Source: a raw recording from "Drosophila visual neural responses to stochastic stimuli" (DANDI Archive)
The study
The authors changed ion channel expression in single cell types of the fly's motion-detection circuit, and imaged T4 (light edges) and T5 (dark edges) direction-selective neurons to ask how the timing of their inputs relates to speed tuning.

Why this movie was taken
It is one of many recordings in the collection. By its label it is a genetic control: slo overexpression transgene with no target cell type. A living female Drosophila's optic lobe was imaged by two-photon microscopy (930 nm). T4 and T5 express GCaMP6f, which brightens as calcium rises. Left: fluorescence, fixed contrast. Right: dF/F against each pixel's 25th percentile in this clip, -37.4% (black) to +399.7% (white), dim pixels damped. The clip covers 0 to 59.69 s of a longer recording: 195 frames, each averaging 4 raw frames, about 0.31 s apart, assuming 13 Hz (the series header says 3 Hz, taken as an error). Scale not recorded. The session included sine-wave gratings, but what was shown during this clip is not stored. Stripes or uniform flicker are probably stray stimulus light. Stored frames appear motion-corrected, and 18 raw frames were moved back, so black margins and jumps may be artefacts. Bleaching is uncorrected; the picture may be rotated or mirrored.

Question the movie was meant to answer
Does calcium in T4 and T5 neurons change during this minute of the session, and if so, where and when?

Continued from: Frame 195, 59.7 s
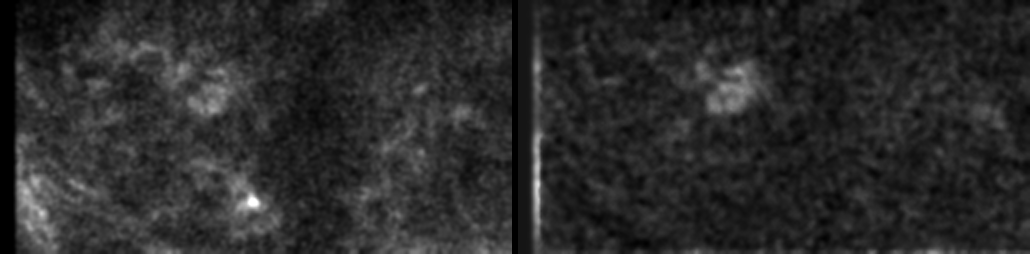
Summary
T4 and T5 neurons detect moving light and dark edges. From other work, differently timed inputs from neighbouring points depolarize them most in one direction, calcium enters, and GCaMP6f brightens. Slo potassium channels help repolarize neurons, but this transgene has no driver, so near-normal activity is expected.

Most neurites stayed near rest between brief episodes. Two weak signals crossed from the near neuropil through the gap into the far arbor, at 12.3-13.8 s and 24.6-26.2 s. Two stronger sweeps then ran the opposite way: from 33.2 s a far-arbor band brightened and its activity crossed the gap and reached the central neuropil by 35.1 s, and from 45.5 s a second sweep crossed to the upper margin of the near neuropil by 47.7 s. Onsets within each pair were 12.3 s apart. Each site lit for about half a second, and the gap itself responded as strongly as the arbor.

A central patch behaved differently, staying raised for about two seconds or more at 8.6-11 s, 29-36 s and 57.2-59.7 s without travelling. The intense process became about a third brighter between 8 and 12 s as its outline changed, probably through focus, and otherwise showed only small rises as sweeps passed.

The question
Yes: calcium changes, in brief local episodes. The clearest is the far-arbor band at 33.5 s, raised in fluorescence and dF/F while the intense process holds its place. The far arbor responds again at 45.5 s, and that sweep continues through the gap (46.2 s) and near neuropil until 47.7 s. The central patch responds at 9.8, 33.5 and 59.7 s. Weaker crossings in the other direction come at 12.3-13.8 and 24.6-26.2 s. The 0.0 s frame shows the quiet state. Focus drift leaves the exact size of these signals uncertain, but it does not explain their order, because resting neurites hardly move or change as the sweeps pass.

The timing points to visual drive. Three recordings from other flies of the same session type, also controls, show population rises within about two seconds of the same times, near 12-13, 25, 34-36, 47 and 58-59 s, with the first two travelling one way and the next two the other way. A fourth matched only in part, and a fifth, with weak signal, showed none. Spontaneous activity or chance brain movement would not be shared between flies. Without a stimulus record or separate T4 and T5 labels, the movie cannot show what was displayed, which cell type responded, or any slo effect.

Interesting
1. *Sweeps in opposite directions.* Two passes went toward the far arbor and two came back, lighting different parts of it. This would suit an edge or bar crossing a retinotopic map and then reversing, with each direction driving a different T4/T5 subtype and layer. High confidence in calcium and in the order, moderate in this cause. Test with bars moving both ways, volumetric imaging and a calcium-independent red marker.

2. *A site that does not travel.* The central patch rose with a small far-arbor spot near 10 s and again near 59 s, and by itself just before the sweep at 33 s, but hardly took part in the 46 s sweep, which lit the neuropil around it. It may hold another direction subtype or receptive field. Moderate confidence. Map it with four directions and both edge polarities, using T4- and T5-specific drivers.

3. *A 12.3 s cycle.* Activity recurs at multiples of about 12.3 s, and the patch and spot return together after about four cycles. This probably follows the stimulus sequence, perhaps with each pair of passes being a light and a dark edge, which is a guess. High confidence in the timing, low in the identity of the stimulus. Align the full recording with the stimulus log, and compare with darkness.

